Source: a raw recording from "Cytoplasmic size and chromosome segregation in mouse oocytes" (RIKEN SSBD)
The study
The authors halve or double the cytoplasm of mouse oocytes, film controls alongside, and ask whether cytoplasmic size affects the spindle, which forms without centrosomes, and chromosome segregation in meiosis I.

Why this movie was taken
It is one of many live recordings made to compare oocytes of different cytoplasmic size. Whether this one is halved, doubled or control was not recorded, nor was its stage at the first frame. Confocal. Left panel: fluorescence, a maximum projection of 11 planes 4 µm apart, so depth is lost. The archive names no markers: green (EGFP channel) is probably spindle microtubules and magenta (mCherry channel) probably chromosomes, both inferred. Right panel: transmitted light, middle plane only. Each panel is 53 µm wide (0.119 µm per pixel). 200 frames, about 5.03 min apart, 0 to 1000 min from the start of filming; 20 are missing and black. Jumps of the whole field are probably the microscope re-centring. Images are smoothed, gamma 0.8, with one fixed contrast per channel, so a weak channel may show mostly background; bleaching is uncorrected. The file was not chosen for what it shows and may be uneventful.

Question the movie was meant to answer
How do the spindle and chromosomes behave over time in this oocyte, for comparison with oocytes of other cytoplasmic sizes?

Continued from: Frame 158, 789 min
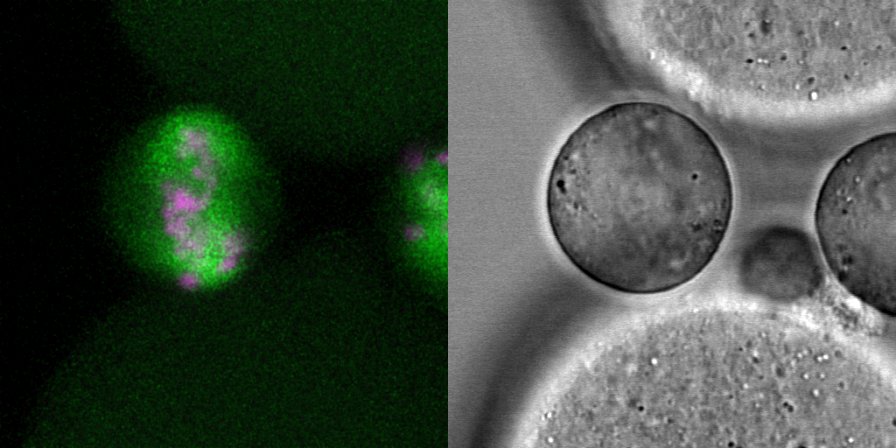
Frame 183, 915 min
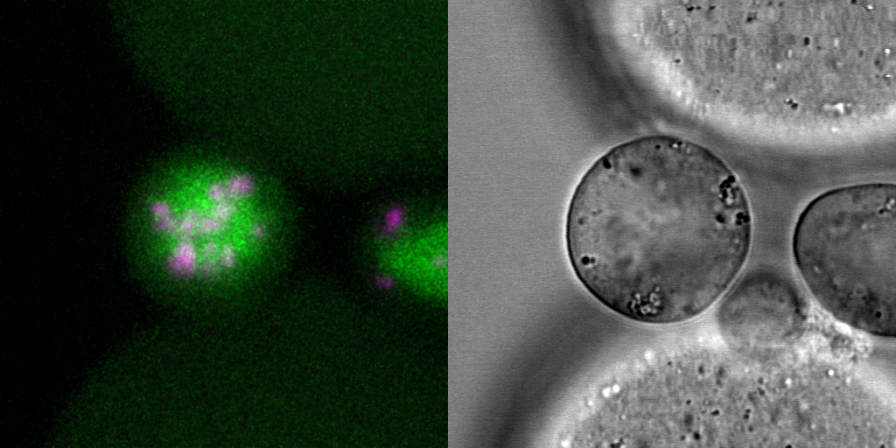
The polar body briefly shows a bipolar spindle with a partial metaphase plate, then is seen mostly end-on. From 804 to 824 min its array is 21–22 µm long, and a short bar of chromosomes crosses the middle, clearest at 819–824 min, while others stay at both poles. Some chromosomes therefore congress, probably under balanced pulling, while the polar ones remain poorly attached or attached to one pole only. Lagging chromosomes in an abortive anaphase could look similar, but chromosomes lay near both ends before the bar appeared and the poles do not move apart.

By 844–875 min the array measures only 13–15 µm and the chromosomes look clustered; it lengthens to 17–18 µm at 880–885 min, then looks compact again by 915 min. The granules keep changing too, so rolling explains most of this, although some real shortening is possible. No nucleus forms and no two-set anaphase is seen.

Refractile granules now gather in larger clusters near the cortex. This could be early deterioration or organelles excluded by the array, but the cell stays smooth and about 22 µm wide.

In the larger neighbouring small cell, the microtubules taper toward one visible end by 915 min, with separate chromosomes beside and beyond it. This suggests a spindle pole with misaligned chromosomes there too.

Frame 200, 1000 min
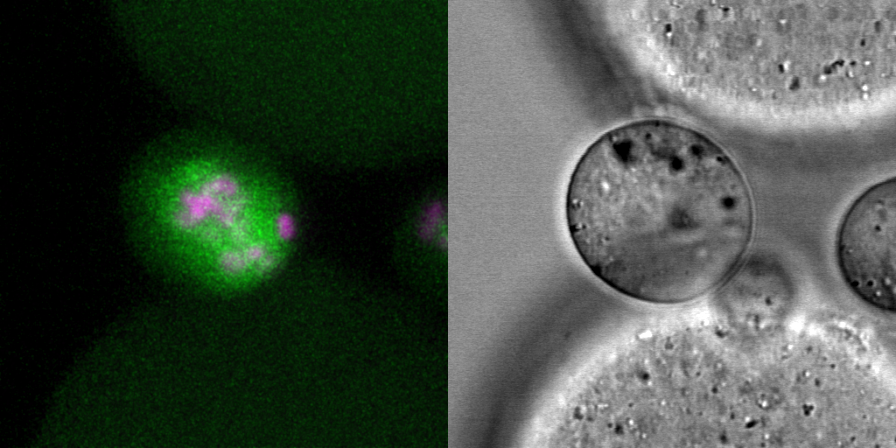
The polar body ends the recording condensed, without a nucleus and still unaligned, about nine hours after its extrusion. Its microtubule array lengthens again in view, reaching roughly 20 µm at 960–970 min, which supports reading the compact views as mostly end-on. Chromosomes occupy the whole length of that array, with no plate across it, and a bar-shaped clump sits beyond its dense microtubules. The partial plate of 804–824 min has therefore probably not been kept. A similar clump stays near the cell margin through 1000 min, probably a chromosome or two poorly captured by the spindle. The two uneven groups at the end remain linked by fainter chromosomes, so they do not show anaphase.

Larger dark bodies collect near one side of the cortex. Organelle clumping or early ageing could explain them, but the cell remains smooth and 22 µm wide.

The larger neighbouring small cell again shows a tapering pole with chromosomes near it. Its flank is indented at 935–955 min, but it leaves view before division can be distinguished from passive bending. No oocyte spindle is visible at the end.

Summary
The oocyte builds a spindle without centrosomes, probably by nucleating microtubules around its chromosomes and sorting their ends into poles, then uses it to separate homologs. It begins with chromatin ringing the nucleolus (0 min). The germinal vesicle probably breaks down between 5 and 15 min, and bivalents spread over a microtubule ball from about 85 min. The ball stays round to about 297 min, lengthens from 15 to 24 µm by 322 min, and carries a tight plate by 417 min. Anaphase I begins between 447 and 452 min, and the polar body is bulging out by 457 min. By 492 min two compact homolog sets flank a pinched central spindle, whose microtubules are gone by 538 min.

The oocyte and its roughly 22 µm polar body then reassemble microtubules around condensed chromosomes without forming a nucleus. The metaphase II-like spindle seen at 678–749 min belongs to a neighbouring oocyte. The polar body makes a bipolar array with a short plate at 804–824 min, but some chromosomes stay at its poles, and they are unaligned at 1000 min.

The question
The movie answers this partly. It shows meiosis I in this oocyte well: a long ball stage (60–297 min), bipolarity by 312 min, gradual congression (337–417 min) and anaphase I between the 447 and 452 min frames. Two chromosomes lie between the sets at 452 min but none by 457 min, so any lag was brief and no chromosome was visibly left in the midzone. Correct segregation is not shown, because chromosomes cannot be counted or homologs identified in the projection.

The movie cannot show the effect of cytoplasmic size. The treatment is unknown, although an outline of 57–65 µm at the imaged levels argues against doubling, and one oocyte gives no comparison. Its own meiosis II is lost after 583 min, when the field follows the polar body.

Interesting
1. The polar body keeps condensed chromosomes on a microtubule array for hours, and even with a partial plate (804–824 min) it leaves chromosomes at both poles. Its small volume, shortage of regulators or ageing could weaken attachment. I am confident of persistent misalignment, not its cause. Track kinetochores and attachment stability in polar bodies of different sizes, and transfer oocyte cytoplasm into them.

2. The oocyte takes about four hours to turn its first ball bipolar, yet has an elongated array 20–25 min after its midbody disappears. Retained microtubules, high CDK1 activity and factors such as PRC1, which supports bipolarity in meiosis II without kinetochores (PMC7253481), could provide a shortcut. The contrast is fairly certain, the mechanism a guess. Depolymerise microtubules briefly after anaphase and time their recovery.

3. The first spindle's edge stays about 6–10 µm from the cortex until late, and a pole reaches it only at 452 min, as anaphase starts; the polar body is rather large. Late or incomplete migration could place the cleavage plane deeper. Confidence is low, because depth is lost and the cell rotates. Measure spindle-to-cortex distance and polar body volume in 3D, with actin-driven migration perturbed.

